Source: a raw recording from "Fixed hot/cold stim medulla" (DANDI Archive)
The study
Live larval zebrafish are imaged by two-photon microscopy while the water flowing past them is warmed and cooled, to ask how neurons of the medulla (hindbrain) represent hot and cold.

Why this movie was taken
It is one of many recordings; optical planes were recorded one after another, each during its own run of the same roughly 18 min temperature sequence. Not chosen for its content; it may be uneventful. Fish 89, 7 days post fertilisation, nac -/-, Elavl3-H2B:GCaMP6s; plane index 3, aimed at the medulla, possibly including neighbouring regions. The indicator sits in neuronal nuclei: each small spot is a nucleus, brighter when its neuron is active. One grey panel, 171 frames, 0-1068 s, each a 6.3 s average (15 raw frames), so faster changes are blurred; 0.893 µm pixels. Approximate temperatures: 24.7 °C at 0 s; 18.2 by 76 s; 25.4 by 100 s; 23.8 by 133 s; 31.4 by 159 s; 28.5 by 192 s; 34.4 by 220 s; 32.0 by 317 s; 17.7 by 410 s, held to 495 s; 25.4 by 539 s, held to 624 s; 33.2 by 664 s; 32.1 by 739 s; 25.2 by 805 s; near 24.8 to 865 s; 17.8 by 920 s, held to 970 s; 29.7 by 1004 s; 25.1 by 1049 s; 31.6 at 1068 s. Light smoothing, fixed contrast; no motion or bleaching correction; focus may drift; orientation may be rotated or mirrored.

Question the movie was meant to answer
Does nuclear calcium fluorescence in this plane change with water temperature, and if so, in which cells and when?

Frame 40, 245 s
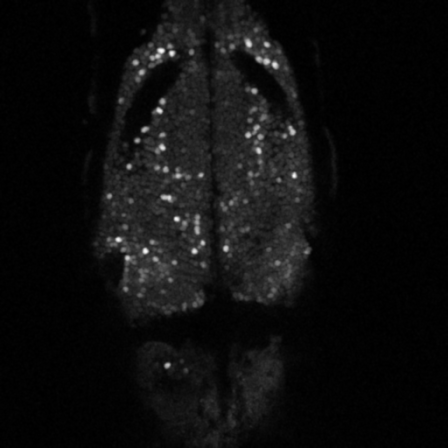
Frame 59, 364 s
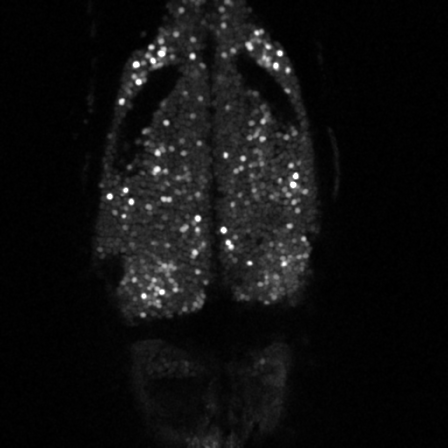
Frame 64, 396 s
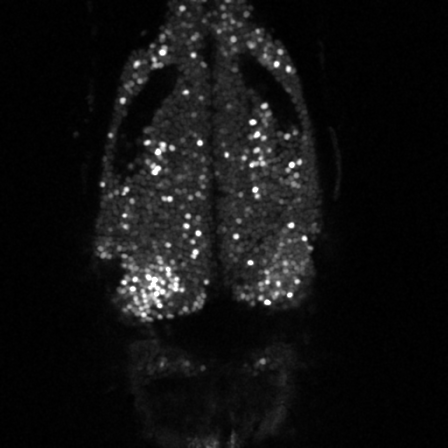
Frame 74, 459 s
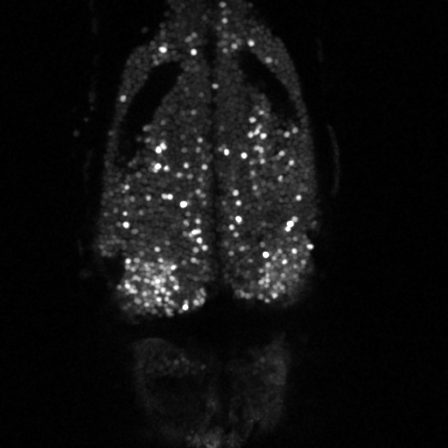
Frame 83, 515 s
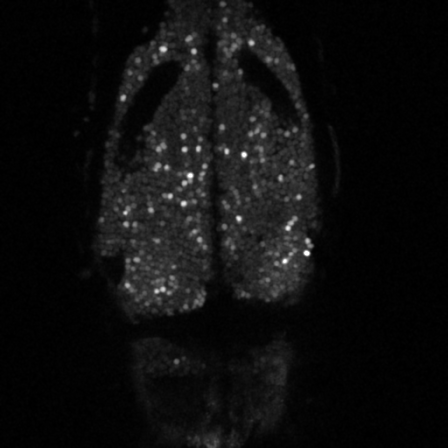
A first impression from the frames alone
Midline groups switch sides: left and right fire alone, together or in turn at similar temperatures. At 333 s, cooling from heat, one group is intense while its opposite number is weak. At 653-666 s, during and just after heating, only the opposite trio is intense. By 697 s the first side is moderately active and the trio has faded. Both are active at 729-766 s, the first side alone remains at 792-854 s, and the trio's side is alone again at 1005 s. The same positions also join the 766 and 986-993 s bursts. Temperature alone does not predict which side is active. From other work, larval zebrafish hindbrain contains left and right populations with slowly alternating activity that bias turn direction. These groups could be such motor-bias neurons, gated by heat or its removal. That identity is a guess.

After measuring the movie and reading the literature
Midline hindbrain cells sometimes fire one-sidedly
In one recording of one zebrafish larva, three neurons on one side of the hindbrain midline and four on the other were sometimes active on one side only, and one side tended to light up alone after strong warming (3 of 5 strong warming steps, plus one single frame), but the two sides were more often active together than a left-right seesaw would be.

The proposed motor-bias identity could not be tested: there is no tail record, no atlas registration and no repeat of this plane in this fish. What can be judged is the activity of seven nuclei beside the midline, three on the left of the image and four on the right.

Most described one-sided moments are real signals. At 333 s the right group stands at 9.5 times local background against 4.0 on the left; at 653-666 s the left is near 8 with the right at baseline, 1.4; at 760 s both are high; at 791-854 s only the right is active; at 1005-1011 s only the left. Two details fail: both groups are active from 333 to 383 s, and the 1005 s trio exchanges one member.

The groups do not take turns as a seesaw. With temperature regressed out they correlate at +0.43, and remain at +0.44 to +0.51 when poorly focused frames are removed; they are active together in 25 of 168 frames, about ten expected. That coupling is ordinary, since 15% of medial cross-side pairs match it. Averaging to 6.3 s, with a slow nuclear indicator, would hide alternation of about 20 s or faster.

Temperature history may matter, but the evidence is thin. Left-only frames occur at 4 of 7 warming ramps, one of these a single frame; two ramps show nothing one-sided and the 495-539 s ramp favours the right. Only three left-only runs outlast one frame. The right-only runs include one at steady 25 C. A strong shift-test result (0 of 170) used windows chosen after inspection, and a temperature model does not predict the side difference in the held-out half above its null.

Processing could contribute. No motion correction was applied, ramps shift the focal plane, and left-only and right-only frames tend to fall in opposite drift states. Background matching with active nuclei masked supports 653-671 s as genuine; 785-841 s and 1005-1030 s remain doubtful. Averaging could merge alternation but would not silence one side.

None of five other movies showed a comparable pair, though my tests there are insensitive to small groups. Plane 8 of this fish has right-side cells active at warming ends, against a fixed left preference.

The nearest work describes the anterior turning region at constant temperatures from 18 to 33 C, with both sides active longer in the cold (PMC10171858). These nuclei are near baseline in the cold. I favour mixed thermal or behaviour-evoked tuning at about 40%, a turning-region identity at about 25%.

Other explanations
1. ARTR/hindbrain-oscillator neurons biasing turns, about 25%. For: apparently rostral medial position (by eye), one-sided, both-on and both-off states, and an ARTR known to vary with temperature. Against: positive coupling; near baseline at 18 C, where published ARTR is more active (PMC10171858). Frames of 6.3 s and slow nuclear signal would merge alternation of about 20 s or faster into apparent co-activity, so ARTR is not excluded. Turn direction untestable.
2. Focus/tilt artefact, about 20% as the cause of much of the one-sidedness. For: z-drift tracks temperature ramps, and L-only and R-only frames tend to lie in opposite drift states; matches are weak at 785-841 and 1005-1030 s. Against: 653-671, 314-327 and 854-860 s are adequately matched, and other right cells stay visible at 653-666 s.
3. Evoked swims, struggles or arousal, or ordinary heterogeneity among medial cells sampled unequally in a plane that looks rolled, about 15%. For: both groups join the 766 s burst; their coupling is within the range of other medial pairs. Against: R1-3 move almost as one (r 0.92-0.94), and one-sided spells last up to about 30 s without field-wide brightening.

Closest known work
Nearest: PMC10171858 (opened, passages): ARTR in larvae at 18-33 C. Same: left/right rostral hindbrain populations, temperature-modulated, with one-sided, both-on and both-off states. Differs: constant bath temperatures, fast light-sheet imaging, hundreds of cells, faster alternation when warm, longer both-on periods in the cold. Left as new: only one-sided activity of seven nuclei during temperature ramps in one fish, with co-activity in heat and near-baseline signal in cold.
PMC4841782 (opened, passages): ARTR in rhombomeres 2-3, paired medial clusters, highly antiphasic, tied to turn direction. Differs: positive coupling here; no behaviour.
PMC5608914 (opened, passages): hindbrain oscillator, period about 20 s, antiphase sides; proposes temperature gradients as a possible input. Differs: no antiphase resolved here.
PMC12803470 (not opened, abstract): three-state hidden-Markov account of ARTR and behaviour.

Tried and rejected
- Antiphase switching at the scale of the movie: not seen; coupling positive for levels and frame-to-frame changes and after dropping poor-focus frames. Faster alternation cannot be tested in these averages.
- L and R as an unusually coupled pair: rejected; 15% of medial cross-side pairs are as coupled.
- Temperature irrelevant to side: unlikely in its strong form, but not firmly rejected, since the held-out prediction of L-R is not above its null.
- Left-only at every warming ramp: rejected, 4 of 7, with one reversed.
- Hemisphere-wide lateralised mode: none among dominant components in six movies.
- Other cells following L minus R: best positive r 0.37 outside the groups, not side-organised.
- Pure focus artefact: rejected for 653-671 s, not for 785-841 or 1005-1030 s.
- Automatic warming-end detector: missed L1 and L2, so its counts are insensitive. The lookup at (259,262) in a check hit another cell and was not used.

